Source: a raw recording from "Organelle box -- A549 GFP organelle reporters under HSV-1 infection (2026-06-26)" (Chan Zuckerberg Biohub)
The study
Live A549 human lung adenocarcinoma cells, each well carrying one GFP-tagged organelle marker, are left uninfected or given mCherry-tagged herpes simplex virus 1 (HSV-1) at MOI 3 and imaged on a spinning-disk confocal.

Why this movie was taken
It is one of 32 infected fields (wells B1, C1) filmed with this marker, alongside 9 uninfected fields (well A1), in a collection pairing organelle reporters with label-free images. Nobody chose it for what it shows. Four panels show one field: top left, GFP-tagged NPM1 (nucleolus marker), a maximum projection that may not span the cells' whole depth; top right, label-free phase reconstructed from brightfield, one plane; bottom left, the virus's mCherry, which fills infected cells, one plane; bottom right, Hoechst (DNA), one plane. There are 7 frames, at 0, 3, 6, 9, 12, 15 and 18 h after virus was added; 0.352 µm per pixel. Cells can move, divide or detach unseen between frames. Contrast is fixed, with gamma 0.7 on fluorescence, and the brightest parts can saturate. There is no correction for bleaching, drift or focus. Fields of one well may overlap.

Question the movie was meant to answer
No specific question is stated; do the NPM1 marker, DNA, cell appearance or viral mCherry signal change over 18 h after virus addition, and if so when and in which cells?

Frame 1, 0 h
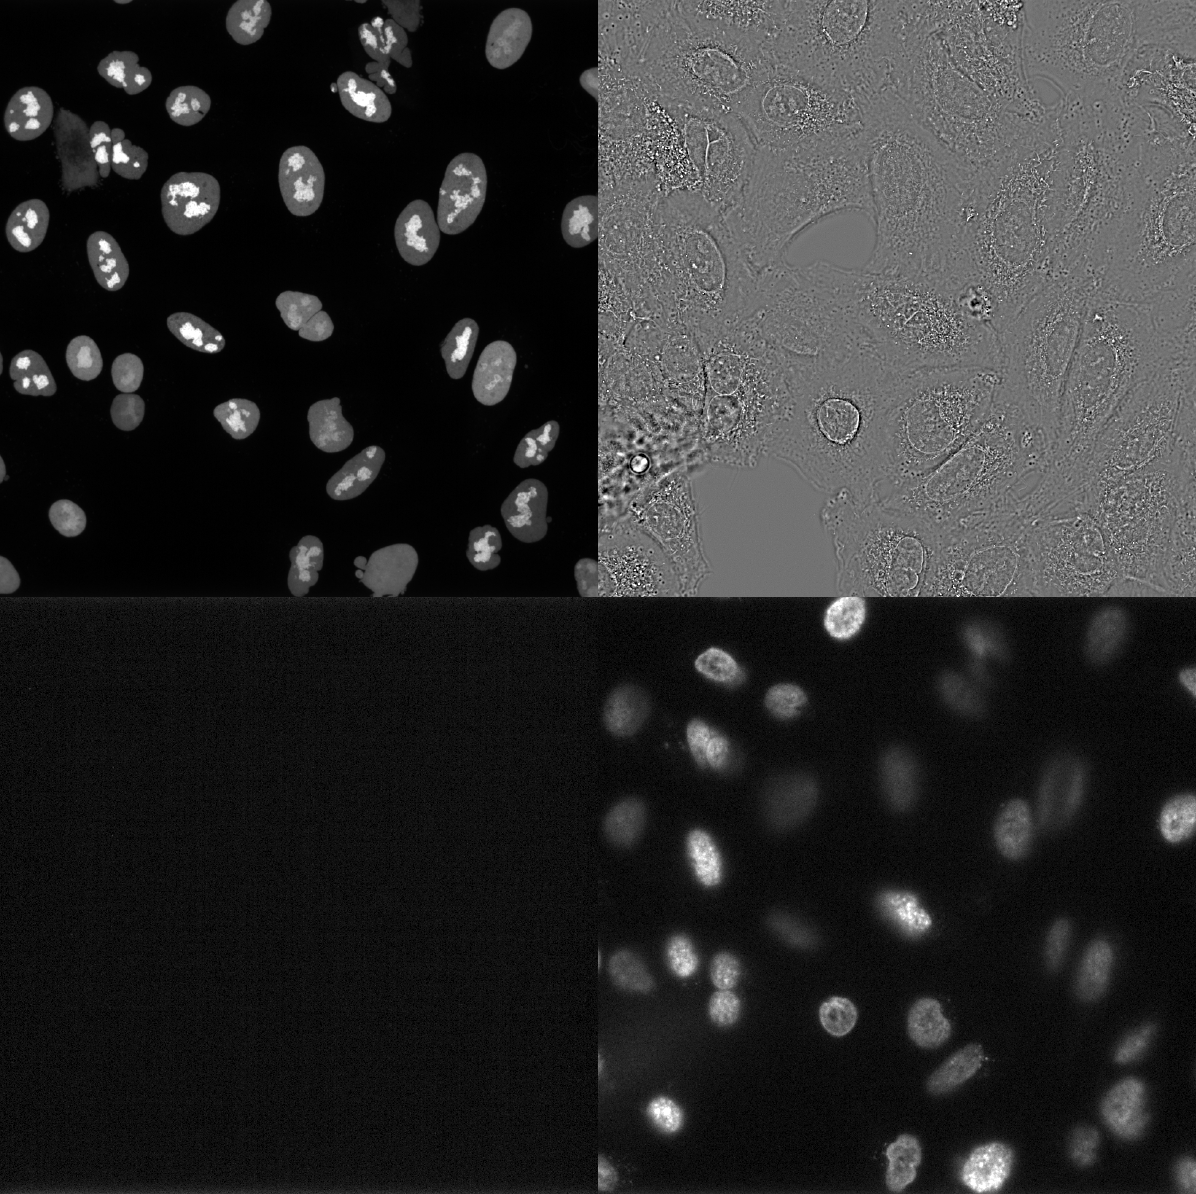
These A549 cells are at the start of infection, and their nucleoli still show the organisation the virus will meet. NPM1 is an abundant protein of the nucleolus's outer, granular layer, where ribosomal subunits are assembled. It is held there by weak multivalent contacts with rRNA and ribosomal proteins, and exchanges constantly with the nucleoplasm, so its distribution is sensitive to rRNA synthesis and nuclear stress. HSV-1 delivers its genome into this same nucleus, where it transcribes and replicates DNA in growing compartments; in other studies this pushes host chromatin to the margin and disperses some nucleolar proteins.

Most nuclei here hold one to several bright, lobed NPM1 bodies over a dimmer nucleoplasmic pool, as expected of active nucleoli. A minority already differ: several have weak nucleolar contrast, and one large nucleus flanked by small micronucleus-like bodies is almost uniformly filled. With no mCherry above background, viral expression is unlikely to explain this; high reporter levels, recent division or prior nucleolar stress are possible causes. Later dispersal must therefore be judged cell by cell. The cells are spread and mostly touching, with a few gaps between them. Hoechst shows textured interphase chromatin in the in-focus nuclei; the fainter, blurred ones probably lie off the single plane.

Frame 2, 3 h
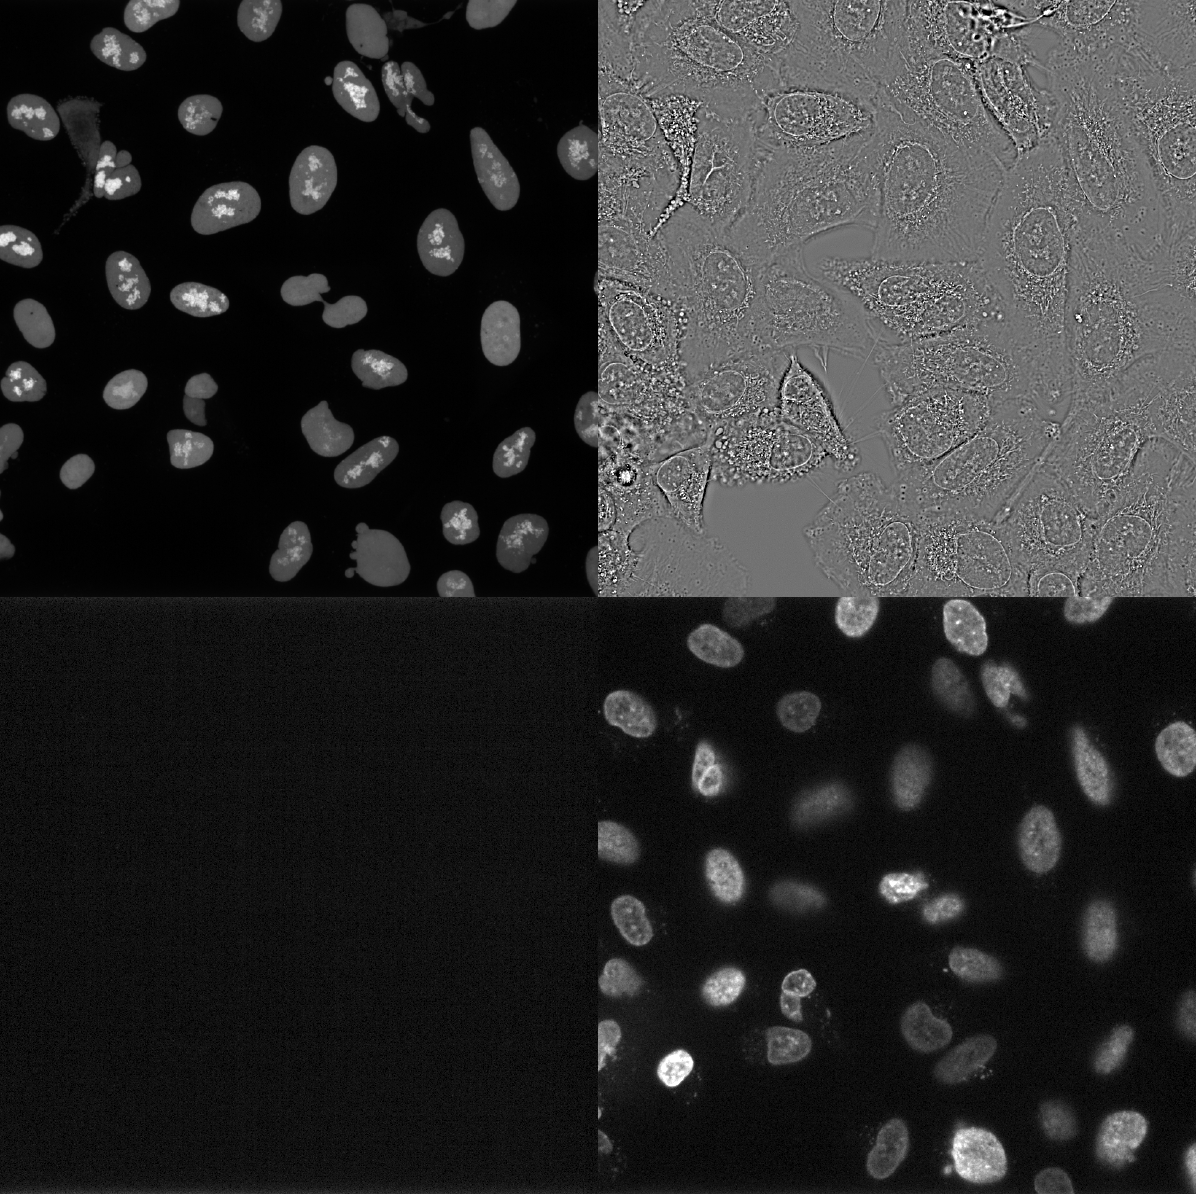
Infection is already loosening NPM1 from the nucleoli of most cells, before any viral mCherry is detectable. Nucleoli that were solid, very bright lobes are now dimmer and more granular: in nuclei followed from 0 h, nucleolar contrast has typically fallen by about a quarter. The nucleoplasm does not brighten to match; it is unchanged or slightly dimmer in most nuclei and brighter in about a quarter, and total nuclear signal is down by almost a fifth. Loss is therefore plainest from the nucleolar pool, and only part of it can be seen as redistribution. Cells that began with weak contrast have gone furthest: one large oval nucleus and a paired or bilobed one are now nearly uniform. The pair's lobes have also moved apart, joined by a thin nuclear bridge. Other cells, including a multilobed nucleus, keep bright nucleoli.

Uninfected wells under the same Hoechst and imaging lose only about 5-7% of nucleolar contrast in this interval, so dye, light and bleaching are unlikely to be the main cause. Early viral proteins acting before the reporter accumulates are likelier. HSV-1 UL24, for instance, is sufficient on its own to relocalise NPM1 (PMC3019417), though nothing here identifies the viral factor. Hoechst shows no clear, widespread chromatin margination, and the cells remain mostly spread and attached, so this is not general cell collapse.

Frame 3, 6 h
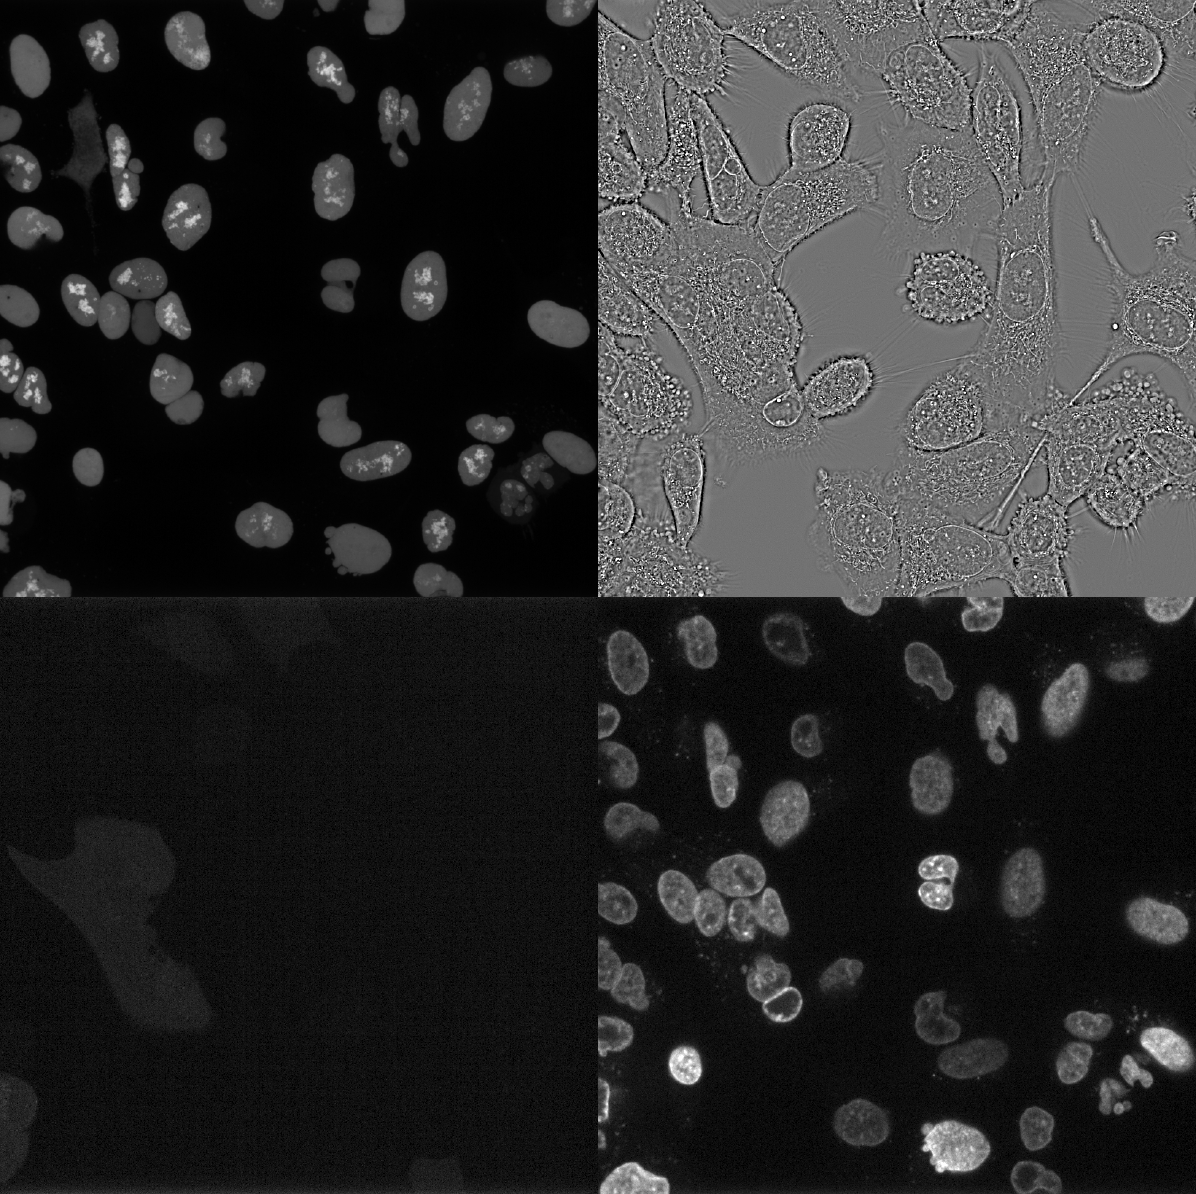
Infected cells have now begun detectable viral reporter expression, and some have probably fused. Faint mCherry is present in several places, strongest in a pair of cells at the field's edge and most extensive in one continuous territory holding about six nuclei, packed together without clear borders between them, whereas nuclei here were well separated at 3 h. HSV-1 glycoproteins gB, gD and gH/gL can join neighbouring cells into a syncytium; tight crowding is a less likely alternative. A further nucleus with bright nucleoli is pressed against the territory but lies outside its mCherry, so it belongs to an unfused neighbour. The nuclei inside differ despite seemingly shared cytoplasm: some keep bright NPM1 nucleoli while others are nearly uniform, perhaps because they joined at different stages of infection.

One nucleus at this territory's lower end has Hoechst confined to a thin rim and diffuse NPM1, as expected if replication compartments displace chromatin and nucleoli are disrupted; one in the bright edge pair has a rim too.

Many mCherry-negative cells have also retracted, leaving wider gaps and retraction fibres. Uninfected cells at this time are instead spreading to close their gaps, so retraction probably belongs to infection and precedes visible reporter. The bilobed nucleus's lobes are pressed together again in a rounded, blebbed cell, so their earlier separation was not completed division. Another cell seems to have just divided: two fragmented small nuclei are rebuilding nucleoli while some NPM1 remains in the cytoplasm.

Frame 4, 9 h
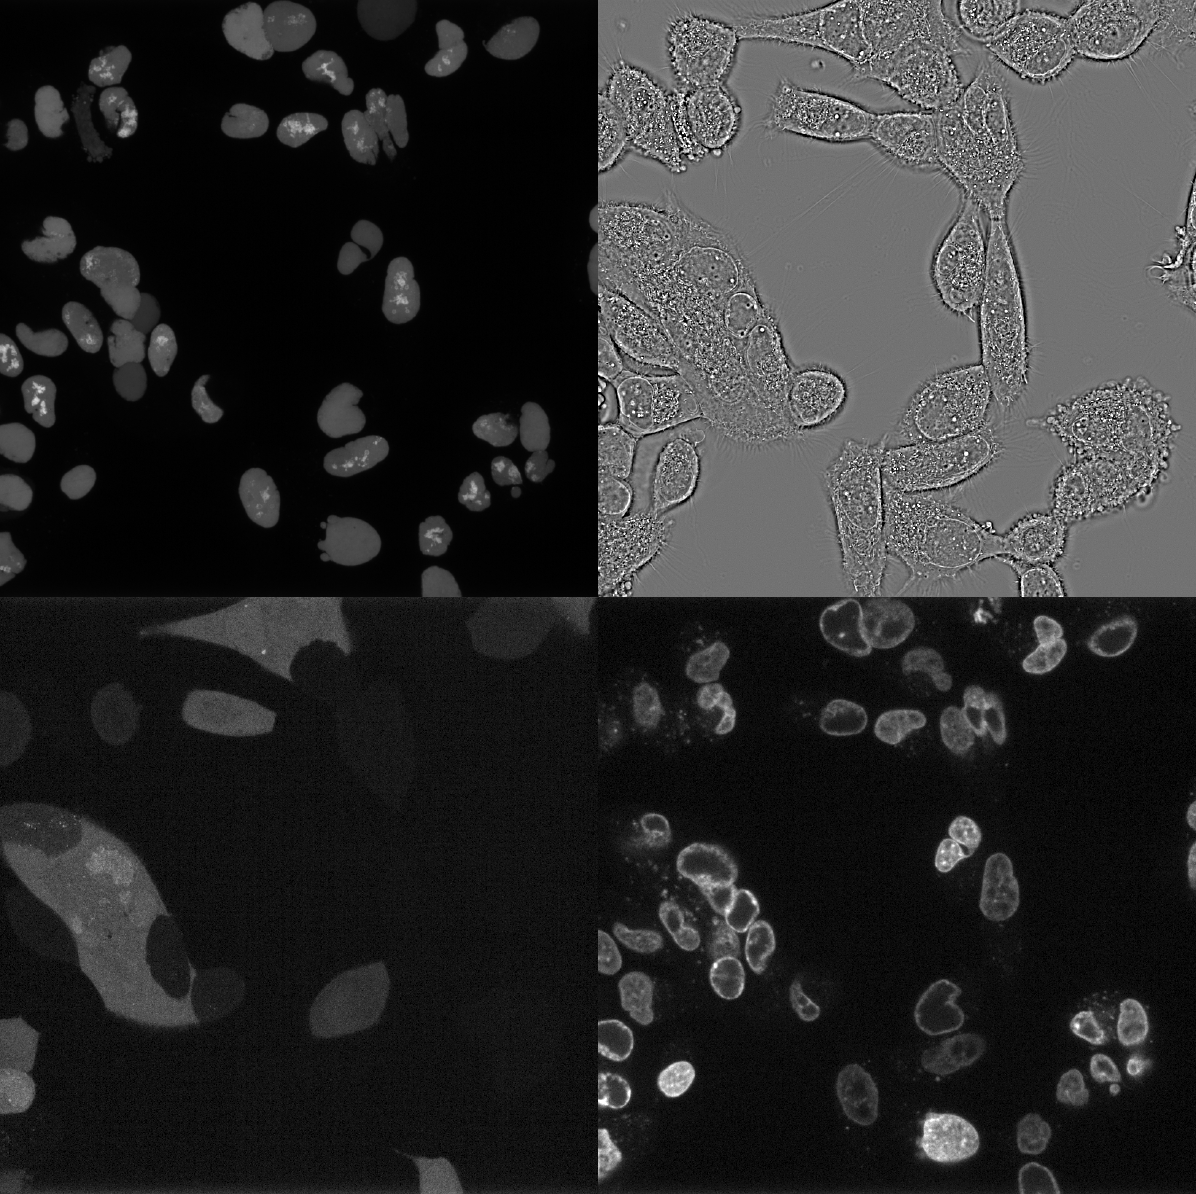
Infection has moved into its nuclear remodelling phase. Hoechst now forms thin rims around dark interiors in most syncytial nuclei and in several separate cells, consistent with viral replication compartments filling the nucleus and pushing host chromatin outward. mCherry has risen about fourfold in the syncytium and appeared in new cells. The kidney-shaped nucleus already had diffuse NPM1 at 6 h, but gains a clear rim and readily visible mCherry only now, so NPM1 dispersal can precede obvious reporter. A rimmed nucleus in another mCherry-positive cell also has nearly uniform NPM1, while its mCherry-negative neighbour keeps bright nucleoli and filled chromatin.

Diffuse NPM1 alone is not diagnostic: the bilobed nucleus and the large blebbed one lack both rims and visible mCherry, so neither can yet be called infected. Within the syncytium's outline, a much dimmer, cell-sized oval surrounds a nucleus keeping some nucleolar NPM1; this cell remains unfused, as do a dim cell at the syncytium's upper edge and another at its lower tip.

A rounded mCherry-negative cell at the field's upper edge has NPM1 throughout and clumped, condensed Hoechst, as expected in mitosis when nucleolus and nuclear envelope disassemble. Elsewhere, cells have contracted into strands around a wider gap, and the cell layer now covers about two-thirds of the field.

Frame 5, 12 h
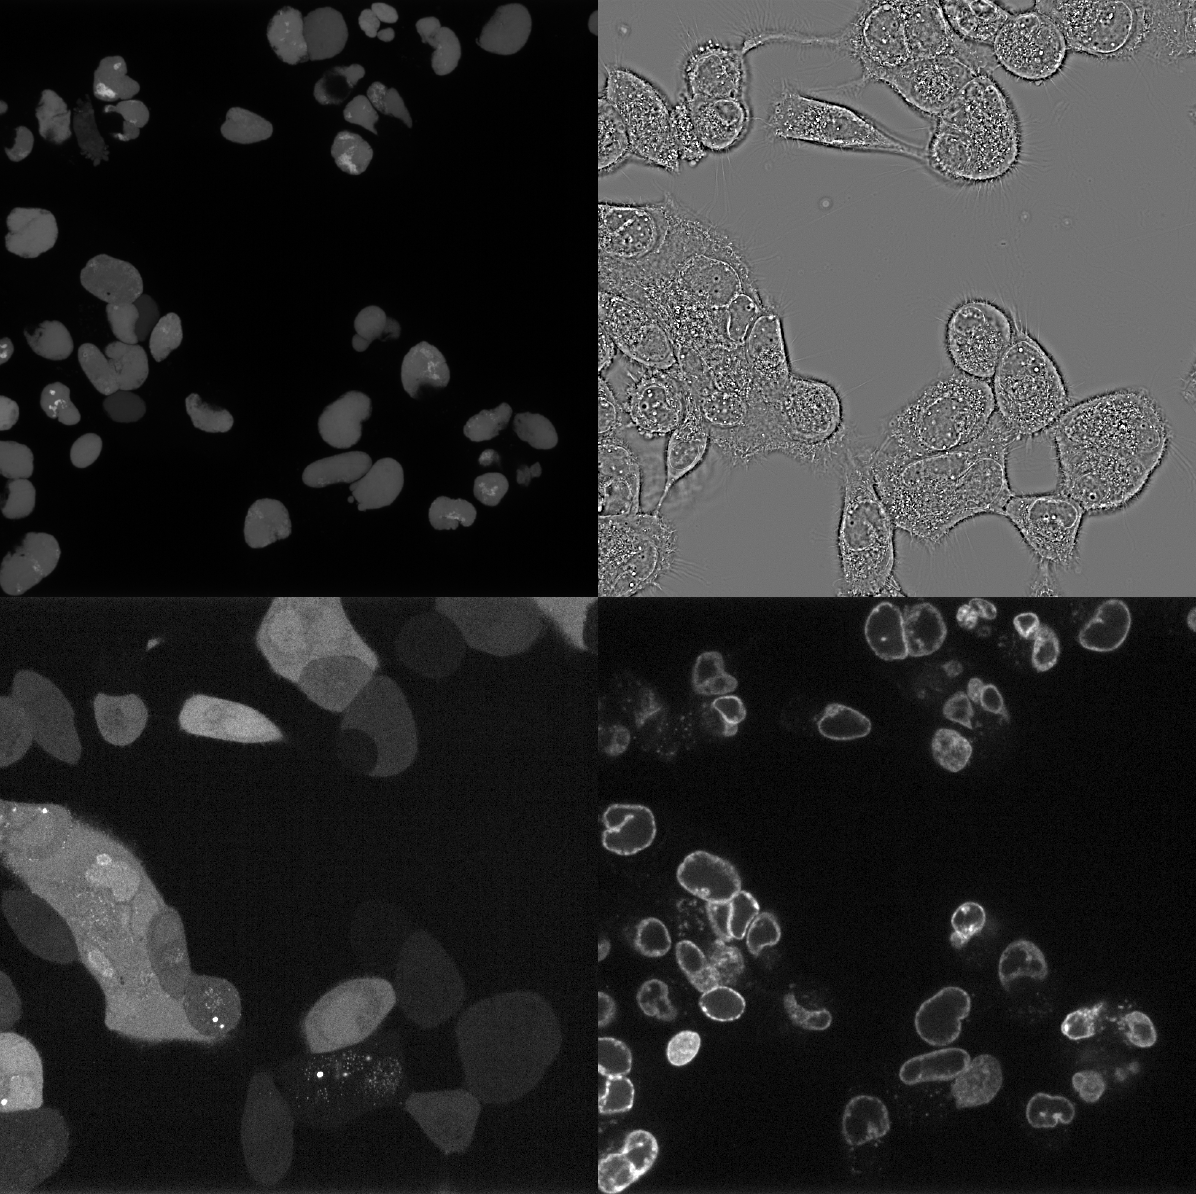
Infection has now spread its signature across most of the field. Dim mCherry fills many cells that were negative at 9 h, and the earlier expressers are brighter. Hoechst rims surround dark interiors in most nuclei; nearly half have almost uniform NPM1, and most others keep only reduced nucleolar remnants. The new rims mostly accompany nucleolar loss, consistent with replication compartments expanding as NPM1 is released.

The elongated nucleus and the blebbed one, in separate cells at 9 h, now lie in one spread cell outline with no visible border, so these cells have probably fused, although overlap is possible. Faint diffuse mCherry, about twice background, and many bright puncta extend around both. The elongated nucleus has a rim and has lost its nucleoli, whereas the blebbed nucleus keeps filled chromatin, so nuclei apparently sharing cytoplasm can be at different stages. The puncta could be material taken up from neighbours or a local pool of viral reporter.

The oval cell within the syncytium now has its own dimmer mCherry and remains distinct, supporting separate infection rather than completed fusion. The dim cell at the syncytium's upper edge has lost its mCherry step, by fusion or its own expression. The bilobed nucleus now has a partial rim and barely detectable mCherry, so infection becomes likelier there. A small bright nucleus keeps filled chromatin without diffuse mCherry. The cell that appeared mitotic at 9 h now holds several small nuclei, as expected after faulty division.

Stretched cells have released or lost their connections and rounded into smooth clusters, probably through weakened adhesion and cytoskeletal change.

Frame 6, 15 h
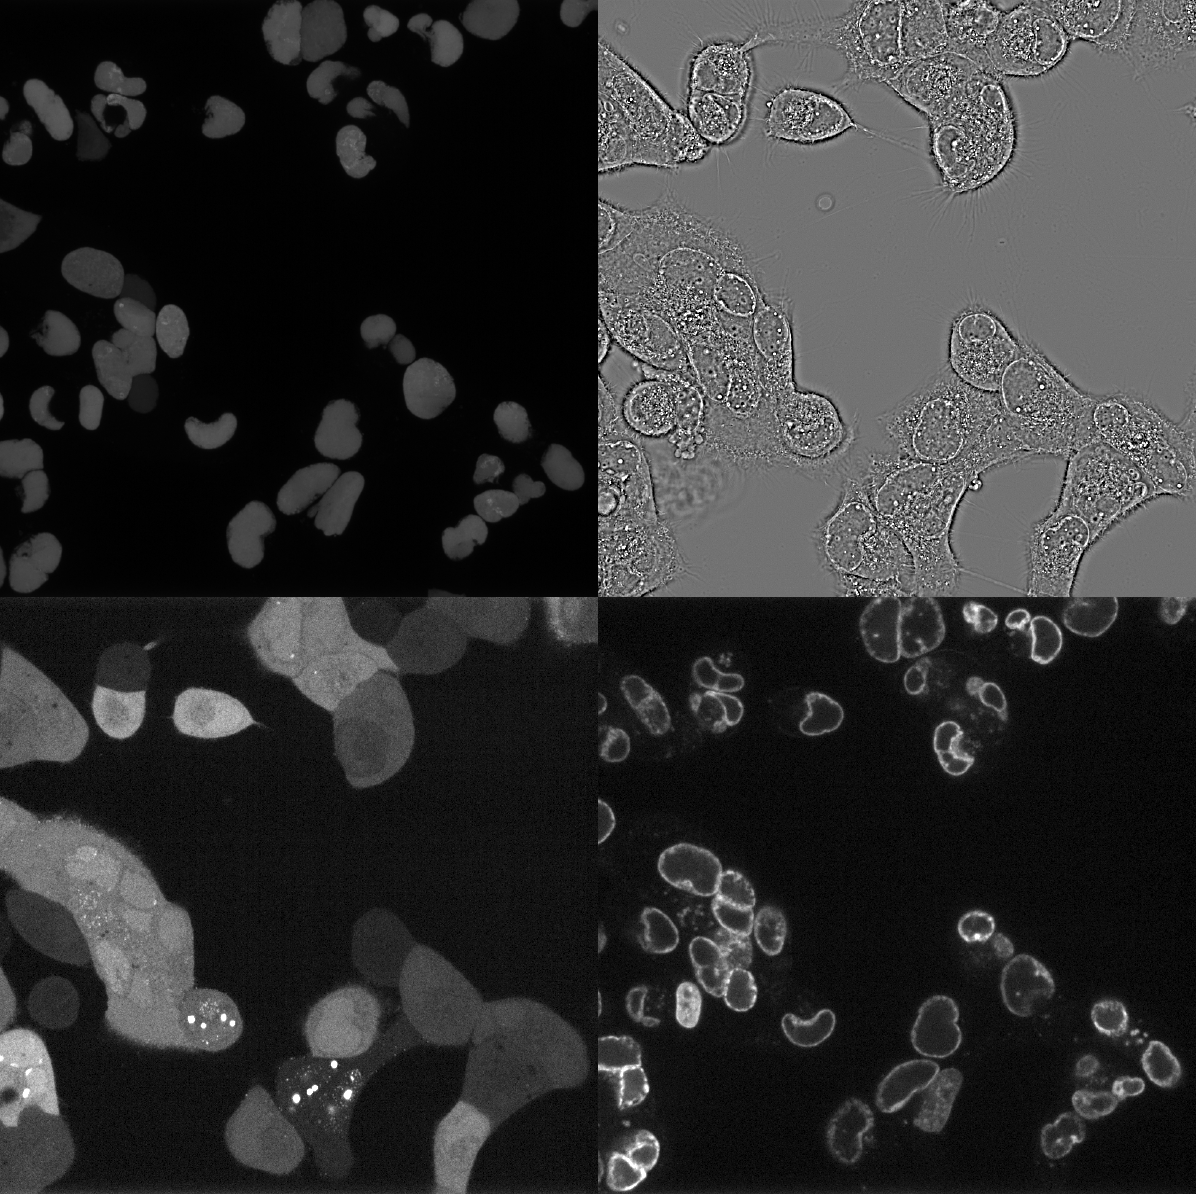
Infection has now caught up with most of the late cells, and one cell already shows a further step: NPM1 has left its nucleus. At the syncytium's upper edge, a cell has NPM1 filling its cytoplasm more brightly than its nucleus, whose thin Hoechst rim remains. NPM1 stays inside this cell's outline and is absent from the adjoining syncytium, although mCherry is equal across the two. Their cytoplasms have therefore probably not mixed freely, and matching mCherry cannot by itself prove fusion.

Elsewhere NPM1 remnants have faded further, leaving nearly uniform nuclei, and a late nucleus in the upper cluster has changed from filled chromatin to a folded rim as its cell's mCherry rose. Many nuclei are now kidney- or crescent-shaped, perhaps indented by cytoplasmic bodies or softened as the lamina is remodelled.

The blebbed nucleus still has filled chromatin although diffuse mCherry around it has at least doubled, so its infection may be late or restricted. Several puncta there have become much larger and brighter while many small ones persist, as expected if vesicles carrying acid-resistant mCherry cluster or fuse.

The oval cell's mCherry now approaches the syncytium's level, through its own expression or by fusion. Other touching cells keep sharp brightness steps, so their cytoplasms have not freely mixed. Rounded cells in the lower cluster have spread again around a gap, so their contraction was at least partly reversible.

